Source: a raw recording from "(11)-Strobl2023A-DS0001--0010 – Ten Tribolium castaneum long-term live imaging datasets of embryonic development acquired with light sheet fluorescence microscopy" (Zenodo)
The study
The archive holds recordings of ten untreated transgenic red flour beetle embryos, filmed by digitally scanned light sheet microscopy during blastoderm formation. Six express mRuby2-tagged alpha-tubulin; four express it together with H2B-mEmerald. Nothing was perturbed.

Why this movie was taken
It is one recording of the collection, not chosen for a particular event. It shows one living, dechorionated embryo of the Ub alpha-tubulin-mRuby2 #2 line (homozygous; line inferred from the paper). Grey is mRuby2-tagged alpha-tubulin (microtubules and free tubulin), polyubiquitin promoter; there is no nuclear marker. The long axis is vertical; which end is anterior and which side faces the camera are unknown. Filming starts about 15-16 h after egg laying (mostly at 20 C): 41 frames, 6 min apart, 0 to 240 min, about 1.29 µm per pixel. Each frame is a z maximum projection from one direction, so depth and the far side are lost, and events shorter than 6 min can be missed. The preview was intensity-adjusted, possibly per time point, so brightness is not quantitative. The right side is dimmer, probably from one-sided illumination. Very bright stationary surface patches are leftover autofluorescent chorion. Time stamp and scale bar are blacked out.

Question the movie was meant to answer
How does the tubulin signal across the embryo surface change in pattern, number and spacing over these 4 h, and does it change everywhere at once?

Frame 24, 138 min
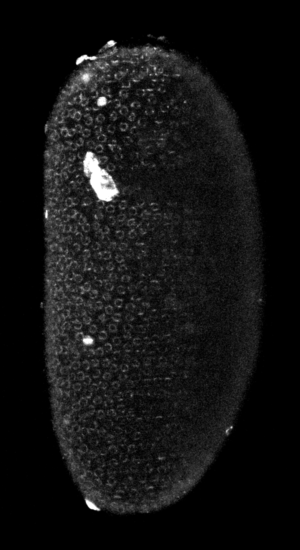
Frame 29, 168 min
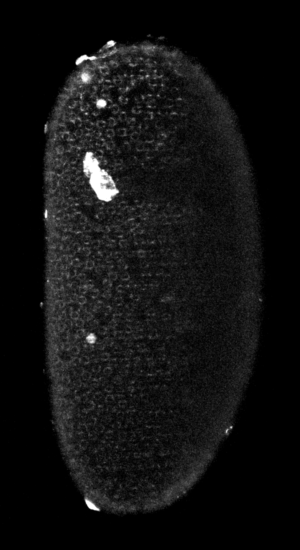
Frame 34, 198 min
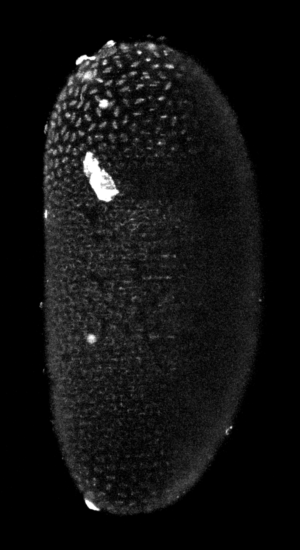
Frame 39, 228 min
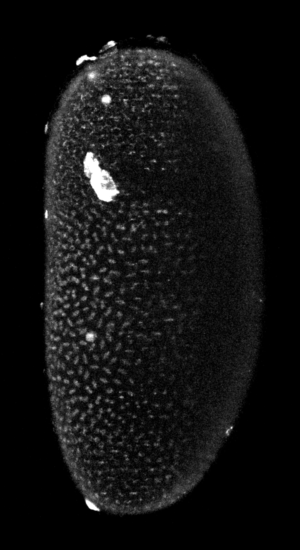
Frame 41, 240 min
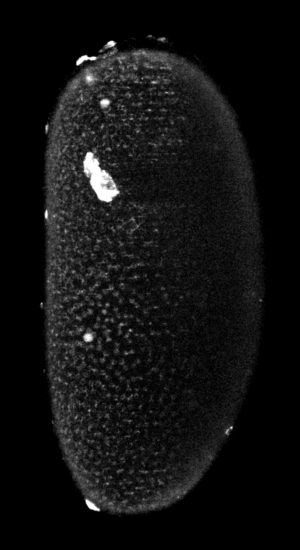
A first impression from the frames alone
Convergence of energids on mid-egg may set up the inward waves of the third mitosis. Seen: after the second mitosis, energids from both sides converge on mid-egg. Afterwards, rings near the upper pole stay distinct with gaps between them, while mid-egg rings merge into a fine mesh. The third mitosis then starts at both poles and ends in a belt beyond mid-egg. Known: in other syncytial embryos, a higher nucleus-to-cytoplasm ratio lengthens cycles. Inference: cortical flow from one mitosis could dilute the poles and crowd the middle, so density would grade cycle length and produce the next wave. This would explain why the leading region changed between rounds without needing a fixed pacemaker.

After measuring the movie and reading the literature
Crowding alone does not explain beetle mitosis order
Nuclei drift toward mid-egg between two divisions in three of four beetle embryos, but local crowding does not consistently match which region divides last: later division goes with higher crowding in three embryos and with lower crowding in the fourth, and position explains most of the link.

The beetle blastoderm forms by nuclei dividing in shared cytoplasm. Each nucleus with its cytoplasm, an energid, shows as a tubulin ring between divisions and a spindle during them. The first reader proposed that energids gather at mid-egg after the second filmed mitosis and that this crowding delays the third mitosis there.

Two tests that the idea needs could not be done: changing the flow or density, and counting density at one fixed time before the third mitosis. What follows is correlation only.

The gathering is real in this embryo, with displacements up to about 26 um from above and 18 um from below, mostly before about 150 min. It is two-sided in 3 of 4 embryos. The wave is real too: the second mitosis spans about 3 min, the third runs from about 196 min at the top and 215 min at the bottom to 229 min beyond mid-egg.

The link is inconsistent. In the main movie only the upper cap is clearly sparse; the lower cap (3.48 spindles per 1000 square um) is close to the belt (3.63-3.66) but divides 11-14 min earlier. In DS0001 energids also converge, yet the middle divides first and the poles last. Its density contrast is weak (0.16, interval -0.15 to 0.49), so it shows a strong wave without clear crowding rather than a clean reversal. Later division goes with higher density in 3 of 4 embryos and with lower density in DS0001, at every detector setting. With full control for position the link is near zero in 4 of 4 (-0.09 to 0.17).

Several results favour the first reader. With pole distance alone controlled, a link of 0.24-0.51 remains in 3 of 4. In DS0002 density outperforms pole distance. Full positional control may also remove a real effect. A modest role for crowding in some embryos therefore stays open (about 20%). In DS0002 and DS0006 part of the third wave is inherited from a gradient of about 8 min at the second mitosis.

The single-sided maximum projection cannot create the wave or the drift, but with the dim side, the chorion patch and an assumed round egg it can bias density, especially in the upper half. Embryo orientation is unknown, so the differing directions may be one pattern seen from different sides.

The passages read in the source paper name the waves without measuring direction or flow. Pole-to-middle waves are established in Drosophila and a density-cycle relation in a cricket. Left as new, within four embryos, are the convergence and the differing wave directions.

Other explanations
(a) Convergence crowds the middle and lengthens its cycle (first reader). For: positive uncontrolled correlation in 3 of 4; DS0002 favours density over pole distance; known density relation in a cricket. Against: 1 of 4 (DS0001) has the opposite wave with convergence and no clear density contrast; lower cap in main; nothing clear after full position control in 4 of 4. About 10% as main cause in all embryos, about 20-25% as a modifier in some.
(b) Reverse or shared cause: density was counted at each region's own division, so late regions had longer to gather energids. For: second-mitosis density predicts nothing. Against, in main only: flow mostly ends by about 150 min, before any third mitosis. Not excluded in the siblings.
(c) Inherited phase from the second mitosis. For: gradients of about 8 min at the second mitosis in DS0002 and DS0006. Against: about 3 min in main and 4 min in DS0001. A part cause in 2 of 4.
(d) Fixed regional difference (germ rudiment against serosa, dorsal against ventral). For: embryos lie in unknown orientations, which could give different apparent directions. Untestable here: no axis marker.
(e) Temperature or light gradient. Against, in main: the second mitosis is nearly simultaneous. Not tested; about 10%.
(f) Projection or display artefact: cannot make the wave, seen frame by frame, but can exaggerate the mid-egg mesh and bias density.

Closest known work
PMC3616919 (opened by passages), nearest for the wave: cites older work that in Drosophila cycles 7-13 nuclei in the middle have slightly longer cycles than polar ones, giving waves from both poles that end in the middle. Same: general form of the main movie's third mitosis. Differs: species; there the two poles start together, here the top leads.
PMC9259616 (opened), nearest for the idea: in a cricket, cycle length rises with local nuclear density, from 3D tracking; flow judged unimportant. Same: density-cycle length idea. Differs: species, and here flow crowds the energids while density is not a consistent predictor.
Left as new: post-mitotic convergence in 3 of 4 Tribolium embryos and differing direction of the third filmed mitosis among 4 siblings; not found in the papers opened.
PMC6047830 (opened by passages): Tribolium fate tracking; the passages returned report no division order.
PMC10645513 (abstract only): cortex-driven flows spreading Drosophila nuclei.
PMC3930475 (Tribolium live imaging) could not be opened, so earlier description in Tribolium is not excluded.

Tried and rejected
Interphase ring matching for fixed-time density: misses crowded or dim rings, so not used to decide. Displacement including telophase intervals: poor matches, replaced by tracking from frame 20; the two disagree for DS0006 (one-way in the second) and on where DS0001 converges (about 0.37 against 0.26). Twelve-bin profile correlations (main 0.75, DS0001 -0.52, DS0002 0.84, DS0006 0.27) agree in sign with the tiles but include bins cut by chorion or the pole edge. Six detector settings: all four signs unchanged. The comparison between embryos (DS0001 densest at 4.18 but mean interval 104 min, main 3.30 and 121 min) is not relied on, because temperature may differ. No further test was run after the first submission, as the call budget was nearly spent.

